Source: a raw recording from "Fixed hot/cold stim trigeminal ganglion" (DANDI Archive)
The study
Larval zebrafish were imaged by two-photon microscopy while flowing water was warmed and cooled in a fixed sequence. Several planes were recorded per fish, each with its own run. Imaging targeted the trigeminal ganglion, which holds the somatosensory neurons of the head; the archive also names the lateral hypothalamus.

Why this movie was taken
It is one recording of many, not chosen for what it shows, and may be uneventful. Fish 59, 6 days old, nac -/-; Elavl3-H2B:GCaMP6s; plane index 2. The sensor is in neuronal nuclei and brightens as calcium rises. The file name says 'vglut', possibly a second label. Single grey panel, 0.434 µm per pixel (about 167 µm wide), 198 frames of 5.4 s (13 raw frames averaged), 0-1073 s. Water: about 24 °C at first, 20.5 at 88 s, 24 by 148 s, 27.8 at 179 s, about 30 from 233 to 321 s, 20.7 at 433 s, 19.4 at 510 s, 23.5 at 558 s, about 29 from 674 to 771 s, 23.8 at 886 s, 19.4 at 981 s, 26.2 at 1034 s, 26.6 at the end. Averaging hides fast events. Motion and bleaching are uncorrected; sideways or depth shifts can mimic activity. The field may include neighbouring brain and ganglia; no structure is labelled, and the view may be rotated or mirrored.

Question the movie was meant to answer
Does nuclear calcium fluorescence in this plane change with water temperature, and if so when and in which cells?

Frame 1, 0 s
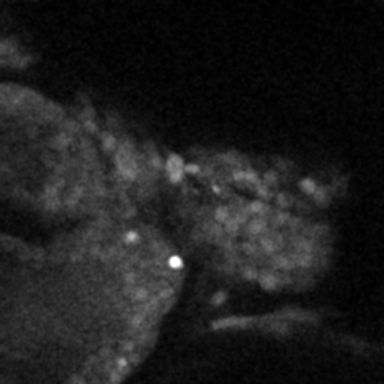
Larval head tissue at rest in roughly 24 °C water shows a compact cluster of rounded neuronal nuclei lying just outside the brain, separated from the brain's smooth edge by a dark gap; this is probably the trigeminal ganglion, although nothing labels it and another cranial ganglion is possible. Trigeminal neurons send one branch into the head skin, where free endings sense touch, chemicals and temperature, and another into the hindbrain. In other work, warming or cooling opens thermosensitive channels such as the TRP family in subsets of these cells, and the resulting spikes admit calcium. Some of that calcium reaches the nucleus, where H2B-GCaMP6s reports it with a lag of seconds, so the sensor follows sustained firing better than single spikes.

The coming cooling and warming should test whether separate cells prefer cold, heat or change itself, and whether brain neurons follow. For now most ganglion nuclei are dim and fairly even, consistent with low calcium, with modest differences that could equally be sensor expression or depth. One nucleus-sized spot at the brain margin is far brighter than its neighbours; it may be an active neuron, a strong expresser or an unhealthy cell, and a single frame cannot tell which.

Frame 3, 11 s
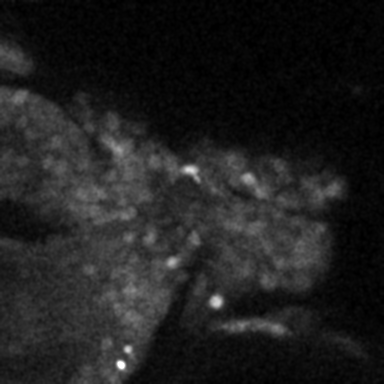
The larva's head is probably shifting in depth, so the plane now cuts different cells; these changes are not evidence of a calcium response. Water is still near 24 °C, giving thermosensory neurons no new stimulus. Anatomy that calcium cannot alter changes over 11 s: the brain's bulging margin straightens and draws back, tissue with new nuclei appears between brain and ganglion, and the elongated structure below the ganglion changes outline. Settling of the mounted fish or a slow body movement could cause this.

The very bright nucleus at the brain margin fades in two steps while an isolated nucleus beneath the ganglion becomes rounder and brighter, as expected of cells leaving and entering focus. Nuclear calcium decay could also take seconds, so activity in the first cell is not excluded. Two adjacent spots along the ganglion's upper border brighten at 5 s and then dim, which is equally ambiguous. Most ganglion nuclei stay dim, with no collective rise. A resting baseline for individual cells must wait until the plane steadies.

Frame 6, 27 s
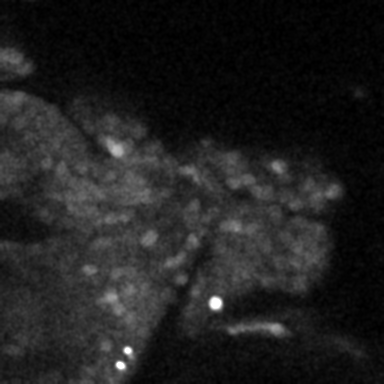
The head is still drifting through the focal plane, but more slowly, so most of these changes again come from cells entering and leaving focus. The water is still near 24 °C. A small nucleus appears at the brain margin by 16 s and stays, the single spot beside it stretches into an elongated pair, and the elongated structure below the ganglion narrows. The isolated nucleus beneath the ganglion brightens mainly by 16 s, then holds, which fits it settling into focus better than a firing burst.

In the outer row of nuclei, one bright cell dims by 22 s as another farther along brightens and stays bright. Spontaneous firing could do this, but so could depth drift. The spot at the row's inner end fades, recovers and fades again, so it shows no trend.

This row has larger, more separate nuclei than the finely packed mass below, across a dark cleft; the "ganglion" of earlier notes may combine two tissues, with the row the likelier sensory neurons.

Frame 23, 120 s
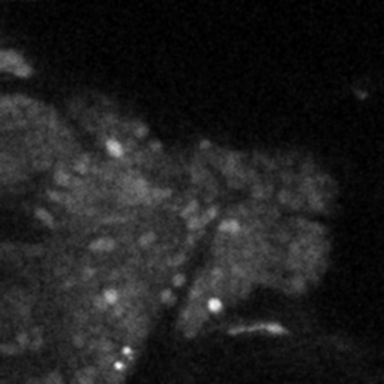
A few sensory neurons probably fired as the water cooled, giving this plane its first plausible temperature response. Two adjoining nuclei at the row's inner edge, beside the cleft, brighten gradually from about 54 s, are clear by 76 s and peak at 87-93 s, around the 20.5 °C trough, and a nucleus at the outer corner of the finely packed mass follows much the same course. In the small cluster beside the brain, one nucleus is brightest at 65 s and its neighbour flares at 87-93 s. All dim by 103-109 s. Surrounding anatomy holds its shape until about 100 s, favouring calcium over refocusing.

Their fading starts as rewarming starts, at 21-22 °C, so they could signal falling temperature, cold itself, or adapt. Zebrafish have lost TRPM8, mammals' main cold channel (PMC9408333), so the transducer is uncertain; one trial cannot exclude spontaneous firing.

Two other row nuclei faded by 44 s with the plane steady, making spontaneous firing likelier than drift. Between 103 and 120 s, as the water rewarms, the head shifts in depth, bringing new elongated nuclei in beside the cleft, so the row's present dimness says little.

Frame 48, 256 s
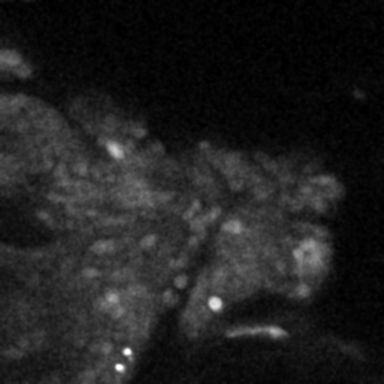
A tight group of neurons at the outer end of the finely packed mass fires in repeated collective bouts as the water warms, making it the best candidate so far for a heat response. The nuclei are dim from 120 to 147 s near 24 °C, lift slightly at 153 s, then flare together at 158 s, near 25.5 °C, in their brightest bout, which is mostly over by 163 s. Further bouts come at about 191, 207-218, 229, 240 and 256 s, as the water climbs to 30 °C, with returns to baseline between most of them. Bouts this short suggest bursts followed by quick clearance of nuclear calcium, rather than a sustained rise that follows temperature.

The nuclei form a ring about 14 µm across around a darker centre, perhaps a small neuropil. The packed mass lies outside the brain's edge across a dark cleft, so a second cranial ganglion, such as the anterior lateral line ganglion that borders the trigeminal (PMC10423815), is likelier than a brain relay.

The head has shifted in depth since 120 s and drifts further, yet between 185 and 191 s the isolated nucleus barely changes while the group doubles in brightness, so the dips are probably real. Most other nuclei show no lasting rise.

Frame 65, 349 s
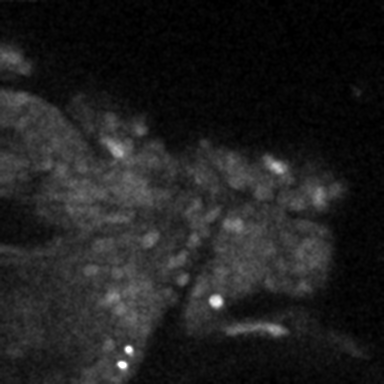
The group around the small neuropil fires in discrete collective bouts on the warm plateau, then nearly stops as cooling begins. Its nuclei fire at 267-272 s, 289 s, 305 s and 316-321 s, returning fully to baseline between, and only a weak bout follows at 343 s. The isolated nucleus stays equally sharp, so these are calcium events. Shared input or coupling could synchronise the cells. With the water near 30 °C throughout the plateau, their timing cannot simply follow temperature; pulses of flow or vibration, if the warming apparatus produces them, are another possible trigger.

One packed-mass neuron beside the cleft flares strongly at 294-300 s, between the group's bouts, so this tissue does not fire as one unit.

As the water falls from 29.5 to 28.5 °C, other neurons brighten: one in the cluster beside the brain by 332 s, an outer-edge row nucleus abruptly at 343 s, then its adjoining partner and one at the row's outer end by 349 s. This probably signals cooling, but single row nuclei also flared at 283 and 305 s in steady warmth. The head begins to shift in depth from about 338 s, so slow brightening is less secure than the abrupt onset.

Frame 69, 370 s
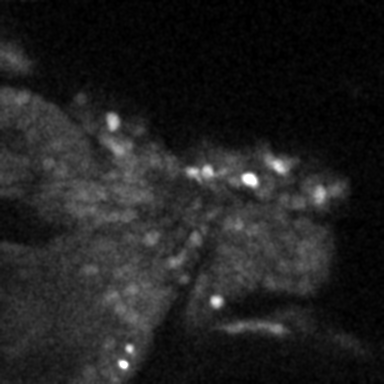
Cooling is probably recruiting sensory neurons in sequence, the strongest sign yet of cooling responses in the row. The outer-edge pair is bright from 354 s, near 28 °C, and stays so to 370 s. A nucleus on the row's inner side, already visible but dim at 359 s, jumps by 365 s and is among the brightest cells at 370 s, as the water passes 27-26.5 °C. In the cluster beside the brain, one nucleus climbs from 354 s while the neighbour that was bright earlier fades.

This stagger could reflect different temperature thresholds, or different firing and calcium-decay rates. The head is also shifting steadily in depth throughout this interval: the brain's outline redraws, nuclei by the cleft dim and two spots at the row's inner end brighten as the tissue around them changes shape. The abrupt jump of one row nucleus beside less changed neighbours favours calcium, but gradual rises, including the one in the cluster, could be cells entering focus.

The group around the small neuropil stays quiet in water still warmer than at its first bout, so absolute temperature alone does not drive it.

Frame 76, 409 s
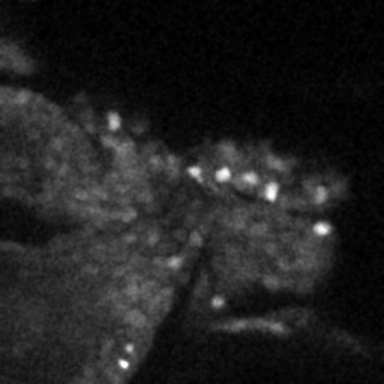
A second set of neurons switches on as cooling continues, while the first set falls silent, so the row probably divides the cooling ramp among cells with different thresholds. The outer-edge pair is still bright at 376 s, near 26 °C, then dims by 381 s and is faint by 392 s. The inner-side nucleus also drops by 392 s but stays moderately bright. Both decline while the water is still getting colder, which suggests adaptation or a limited temperature range rather than sustained cold coding.

Near 23 °C, two row nuclei flanking that cell jump from dim to bright between 403 and 409 s, and a nucleus at the outer corner of the finely packed mass rises over two frames. The head has largely stopped shifting, and their abrupt onset beside unchanged neighbours favours calcium. Synchronous spontaneous firing or a response to movement remains possible.

The group around the small neuropil stays quiet even at 26-25 °C, where it fired during warming, so direction or recent history probably matters as well as warmth; the different depth of this plane is a reservation.

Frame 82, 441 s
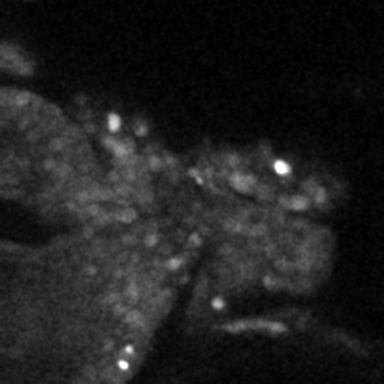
The row neurons recruited near 23 °C fire only a brief bout. The flanking pair peaks at 414 s, drops by 419 s and is near baseline by 425-430 s, while the cell between them fades and the corner nucleus of the packed mass is almost gone by 425 s. The water is still cooling towards 20.7 °C and the isolated nucleus stays sharp, so these cells probably adapt or have a narrow range; the 10-15 s decline fits a short burst followed by slow clearance of nuclear calcium. Their near-synchrony across two tissues keeps a shared trigger, such as movement, possible.

An outer-edge neuron then brightens slightly and flares at 441 s, just as cooling slows near 20.5 °C. It could have a colder threshold or be firing spontaneously, and lies close to where the earlier pair faded.

In the cluster beside the brain, one nucleus stays bright throughout, making it the best candidate for sustained cold coding, and its neighbour rises modestly. The inner-end spot fades as tissue around it subtly reshapes, so slight refocusing may contribute.

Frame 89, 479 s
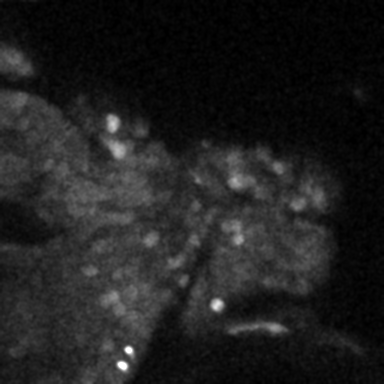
More row neurons fire brief bouts near the bottom of the cooling step, so this activity probably does not report falling temperature alone. The outer-edge neuron that flared at 441 s stays intense to 458 s, while a nucleus on the row's inner side rises at 447 s and peaks at 452 s, and one at the outer end brightens more weakly. All are dimmer by 468 s and fade further by 479 s, although the water is only drifting from about 20.6 to 20 °C. Cold thresholds near 20.5 °C followed by adaptation could explain this, as could spontaneous bursting.

From 463 s the head drifts in depth, so nuclei along the brain margin and the isolated nucleus sharpen and the decay is probably exaggerated. One packed-mass neuron beside the cleft brightens from 474 to 479 s. It lies where a cell flared in steady warmth near 297 s, so a second spontaneous burst is likelier than cold coding or refocusing.

In the cluster beside the brain, the candidate sustained cold cell stays bright but weakens slightly. Its inner neighbour brightens by 468 s, but it had dimmed as the head shifted earlier and now recovers as it shifts back, so focus explains it better than a second cold response.

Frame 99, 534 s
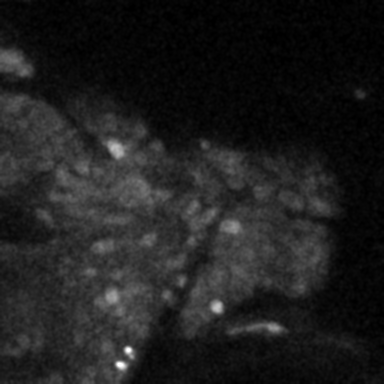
The row neurons fire a last brief bout near the coldest point, then fall silent as the water turns and rewarms. The nuclei bright at 479 s fade by 490 s, when an outer-edge nucleus flares at about 19.7 °C. Its neighbour is brightest at 496 s as the first weakens, and both are gone by 507 s, around the 19.4 °C minimum. Such short, staggered firing fits low thresholds with fast adaptation, or spontaneous bursting that happens to stop here; steady cold coding is unlikely.

In the cluster beside the brain, the nucleus farther from the margin, the candidate sustained cold cell, declines gradually from 490 s and is faint by 534 s, while the inner one stays bright. The fade starts before rewarming, so adaptation is possible, and a depth shift between 523 and 534 s, which brings new nuclei in beside the cleft, probably exaggerates its end.

One small packed-mass nucleus dims at 490 s, rebounds at 496 s and vanishes by 507 s beside a steadier neighbour, as expected of bursting rather than refocusing. The neuropil group stays quiet at about 21 °C.

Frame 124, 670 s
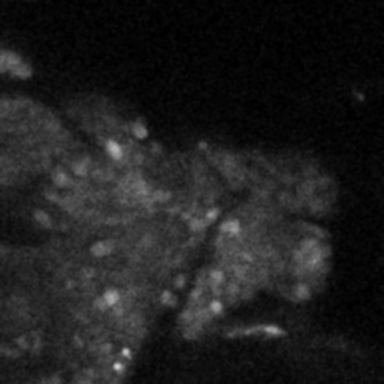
The group around the small neuropil fires again as soon as the second steep warming starts, which strengthens the case for a heat-related response. It is silent through rewarming to 23.5 °C and the slow drift to 24.4 °C at 626 s, then flares together at 637-643 s, within seconds of the ramp beginning at about 24.6-25.3 °C, and again at 659-670 s, at 27-28 °C. The isolated nucleus looks alike at 632 and 637 s, so depth does not explain the onset. Its first bout on the earlier warming came near 25.5 °C, also soon after a steep ramp began.

Other cells fire brief bouts during rewarming. One row nucleus flares from 539 to 561 s; at 599-605 s another row nucleus and several packed-mass cells brighten together, and at 615 s a third row nucleus flares alone. A shared trigger such as movement, spontaneous firing or a transient warming response could explain these.

In the cluster beside the brain, the candidate sustained cold cell stays faint, and it is the inner nucleus that remains bright. An outer-edge neighbour flares at 626-637 s and again, more weakly, at 664 s, both at or soon after the steep warming's start, so a warm response is possible.

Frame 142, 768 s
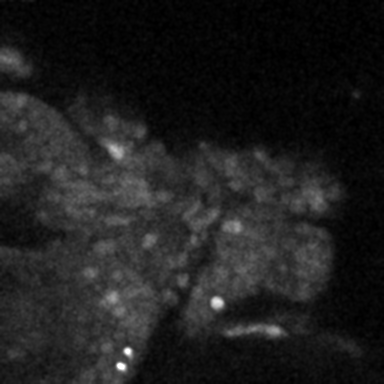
The group around the small neuropil again fires in bouts on the second warm plateau, supporting a warmth-gated mechanism over simple temperature tracking. Its nuclei are active from 675 to 697 s, strongest at 692 s, silent from 703 to 714 s, weakly active at 719 s and silent again to 741 s, all in water near 29 °C. A strong single-frame bout follows at 746 s, at 29.5 °C, and a weak one at 763 s. The 703 s silence is real, because the isolated nucleus and inner-arm nuclei look unchanged. From 719 s the inner-arm nuclei vanish while the isolated nucleus and two lower brain-edge spots sharpen, but the 746 s bout in this shifted plane shows that the group could still be seen. Bouts are sparser here than on the first plateau, so partial adaptation is possible.

One row neuron flares alone at 703-713 s and has faded by 719 s. It lies at the site of the 539-561 s flare, when the water was at 22-23 °C, so it fires spontaneously or to something other than temperature. Several outer-end row nuclei become clearer by 768 s, but refocusing could explain that. The outer-edge neighbour in the cluster beside the brain dims by 675-686 s despite the warmth, so it does not report steady heat.

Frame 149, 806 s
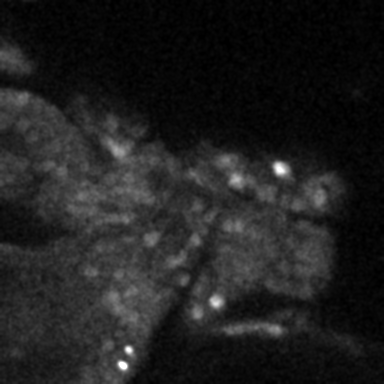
Renewed cooling probably recruits the row's sensory neurons again, the first repeat of the response seen on the earlier long ramp. The row is quiet from 768 to 784 s as warmth gives way to cooling. From 790 s nuclei on its inner side brighten, and at about 27 °C (795 s) one at its inner end and one on its inner side are bright. The latter weakens by 801 s as another nearby rises, and at 806 s, near 26.3 °C, an outer-edge nucleus flares abruptly while the inner-end one fades. The first ramp also recruited row cells while the water was still warm, from about 29 °C down, in the same staggered way. These cells probably signal falling temperature or release from heat rather than cold itself, though I cannot confirm they are the same neurons.

At the row's outer end, nuclei around a darker centre brighten together at 790-801 s and partly fade by 806 s. The head shifted in depth between 768 and 784 s, just before this activity, as it also did early on the first ramp. It then held fairly steady to 806 s, so the flares themselves are probably calcium, but the row's earlier silence was in a different plane. The finely packed mass shows no bout.

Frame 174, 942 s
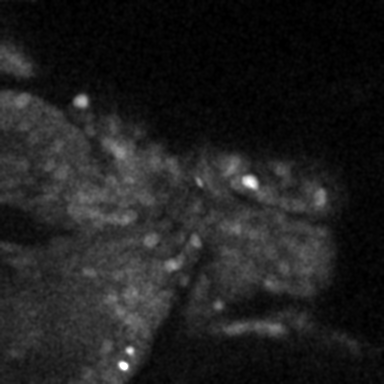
The cooling ramp again recruits the row's sensory neurons in turn, repeating the earlier ramp and strengthening the link to cooling over chance firing. After the 806 s flare single nuclei fire one after another: inner-side ones at 812, 822 and 833 s and one at the inner end at 844 s. The outer-edge neuron that flared at 806 s fades by 817-828 s and fires again from 850 to 861 s, near 24.6 °C. A neighbour flares at 893 s.

A chain of inner-side neurons is then active together at 920-926 s, near 21 °C, about 2 °C colder than the second set on the first ramp. By 942 s most have dimmed while one is intensely bright. This suggests overlapping thresholds with adaptation, though shared triggers, spontaneous bursts or a link to cooling rate remain possible.

In the cluster beside the brain, one nucleus is bright only from 817 to 839 s, exactly as the head makes its largest depth excursion since the start, so focus may explain it. It lies where the sustained cold candidate did but stays dim in colder water afterwards, which weakens that idea. Another, at the outer tip, emerges from 888 s and brightens to 942 s, perhaps a colder-tuned cell, although slow refocusing could contribute. The neuropil group stays quiet.

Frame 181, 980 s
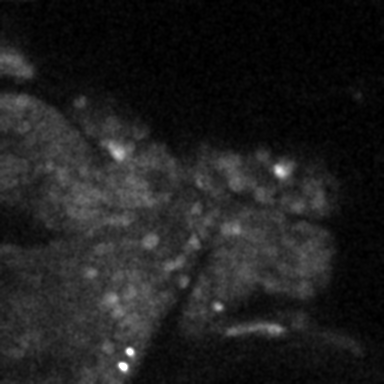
The row's sensory neurons hand activity from one set to another as cooling nears its coldest point, much as on the first ramp. The intense inner-side nucleus peaks at 948-953 s, near 20 °C. At 953 s its inner-side neighbour and a pair closer to the row's inner end join it; all weaken by 964 s and are faint by 970 s. Outer-edge nuclei then light up at 970 s, near 19.6 °C, and one is still bright at 980 s. Outer-edge cells also fired at 20.5-19.7 °C before, so lower thresholds with quick adaptation remain plausible, although outer-edge cells fire near 28-25 °C too. The isolated nucleus sharpens and new nuclei emerge by the cleft late on, so refocusing probably exaggerates some fading.

The group around the small neuropil brightens weakly at 964 s, together with a few packed-mass cells near the isolated nucleus, which are brighter still at 970 s and nearly gone by 975 s. This small bout near 19.7 °C shows that the packed mass can burst without warmth.

In the cluster beside the brain, the outer-tip cell is brightest at 948 s and fades by 980 s despite continued cooling, weakening my cold-tuned suggestion, while the inner nucleus brightens as the plane shifts back.

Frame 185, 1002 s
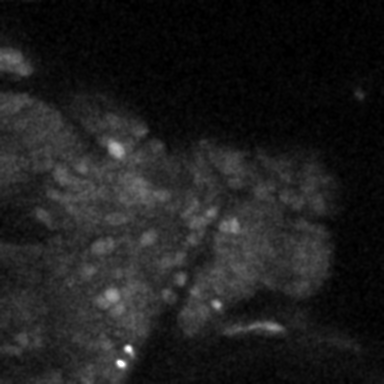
The row's sensory neurons fall silent as the water turns from its 19.4 °C minimum into rewarming, as they did at the first trough. The outer-edge neuron is still bright at 986 s beside a weaker neighbour, drops sharply by 991 s and is indistinguishable by 997 s. Most of that loss comes while adjacent row nuclei and the isolated nucleus look much the same, so it is probably firing that has stopped, followed by clearance of nuclear calcium over roughly 10 s. Adaptation or loss of the cooling drive would both fit, and a spontaneous burst ending by chance is possible.

The head then shifts in depth, mainly from 991 s: new nuclei emerge along the cleft and in the brain while the row blurs. Their appearance is therefore not evidence of a warming response, and the row's dimness at 1002 s is partly optical.

In the cluster beside the brain, the inner nucleus stays bright through the reversal, again arguing against simple temperature coding. The neuropil group stays quiet, as expected before real warmth returns.

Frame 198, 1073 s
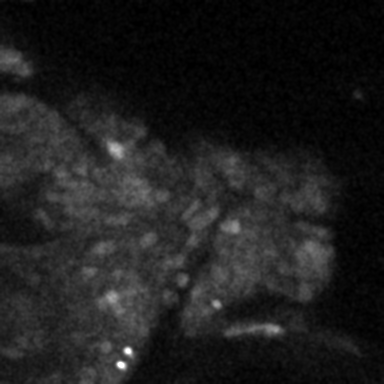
The group around the small neuropil fires again on this third warming, making it the most repeatable warming-linked response in the plane. Its nuclei are dim at 1013 s, fire together from 1019 to 1029 s in water at 25.5-26 °C, strongest at the end, and are dim again by 1035 s. Through 1013-1024 s the isolated nucleus is equally soft, so focus does not explain the onset. The group stays silent while the water slips back to 25.1 °C, and a weaker collective rise comes at 1073 s, near 26.6 °C, as it warms again.

The group was silent at 26-25 °C during both long coolings, so rising temperature may drive it more than absolute warmth; shared input, a network rhythm or flow linked to heating could set its timing. Chance bouts remain possible.

An inner-arm nucleus also brightens at 1024 s, but it fades only slowly, so refocusing may contribute. The row shows no clear flares, consistent with cells recruited mainly by cooling, although the head has shifted back to the depth it held in earlier warmth, where fewer row cells may be in view. In the cluster beside the brain, the inner nucleus stays bright throughout, with no change that follows temperature.

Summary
Temperature-sensing neurons of the head turn warming or cooling of the skin into spikes. Some of the calcium that enters reaches the nucleus, where H2B-GCaMP6s reports it slowly. Two populations probably divide the stimulus here. The row of larger, separate nuclei, the likelier trigeminal ganglion, fires brief, staggered bouts mainly during cooling: a few cells near 76-98 s, successive sets from 343 to 496 s, and again from 790 to 991 s. Different cells flare from about 29 °C down to 20 °C, mostly fading within some 10-30 s, which fits different thresholds with adaptation. They go quiet at both cold troughs.

A ring of neurons around a small dark centre in the packed mass fires collective bouts of 5-20 s on warming: 158-321 s, 637-763 s, 1019-1029 s and weakly at 1073 s. It pauses in steady warmth and is almost silent through cooling (weak bouts at 343 and 964 s). The mass lies outside the brain, so a second cranial ganglion is likelier than a central relay.

The head shifts in depth with the temperature cycle, one way on long cooling and back on rewarming, so the warm periods and the cooling ramps sample different planes. This is the main limit on the reading.

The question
Yes for a minority of cells, with reservations. The ring group is the stronger case: it fires on all three warmings, first at about 24.6-25.5 °C, and its bouts start and stop at constant depth (dim 283, bright 289, dim 294 s). Row neurons flare on both long coolings, some abruptly at steady depth (409, 806 s). At matched depth the row's excess activity on cooling is only about twofold, so part of its silence in warmth is optical. Both patterns recur in related recordings: the warm bouts in three other planes of this fish, and cooling-linked row activity in its plane 0 and in a second fish, where the brain's appearance changes less between warm and cooling periods.

The movie cannot establish thresholds, confirm that the same row cells repeat, or fully separate absolute temperature from its direction. Row cells also flare at 283, 305, 545-561, 599, 615 and 703-713 s without cooling; spontaneous transients are common in trigeminal neurons (PMC10423815). The cell in the cluster beside the brain that looked cold-tuned from 354 to 523 s was dim on the later cold ramp and is not a reliable responder.

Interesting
1. The ring group fires synchronous bouts with silences on warm plateaus (289, 305, 316-321 s; 692, 746 s). Warmth may gate a shared rhythm. But anterior lateral line neurons border the trigeminal ganglion and respond to water flow (PMC10423815), and some bouts fall at matching times in a second fish, so flow pulses or bubbles tied to heating could drive them. Moderate confidence in the bouts, low in the cause. Test with flow pulses at constant temperature, heating without flow change, and ablation of neuromast hair cells.

2. Both populations seem sensitive to direction. Row cells fire on cooling at a still-warm 29-26 °C, and the ring group fires near 25 °C on warming but not on cooling. They may signal temperature change, or adapt from recent history. Exceptions exist: matching groups in another plane and another fish each fired once during cooling. Low to moderate confidence. Test with ramps of varied rate and start point in randomised order, volumetric imaging to remove the depth confound, and channel mutants; zebrafish have lost TRPM8, and their cold sensor GluK2 is reported to open only at or below 18 °C (PMC9408333), colder than any water here.

3. At 409 and 599 s, row and packed-mass nuclei brighten at nearly the same time. Movement, touch from the flow or a shared arousal signal could trigger both tissues; chance is possible. Low confidence. Test by recording tail movement, imaging paralysed fish, and running constant-temperature flow controls.

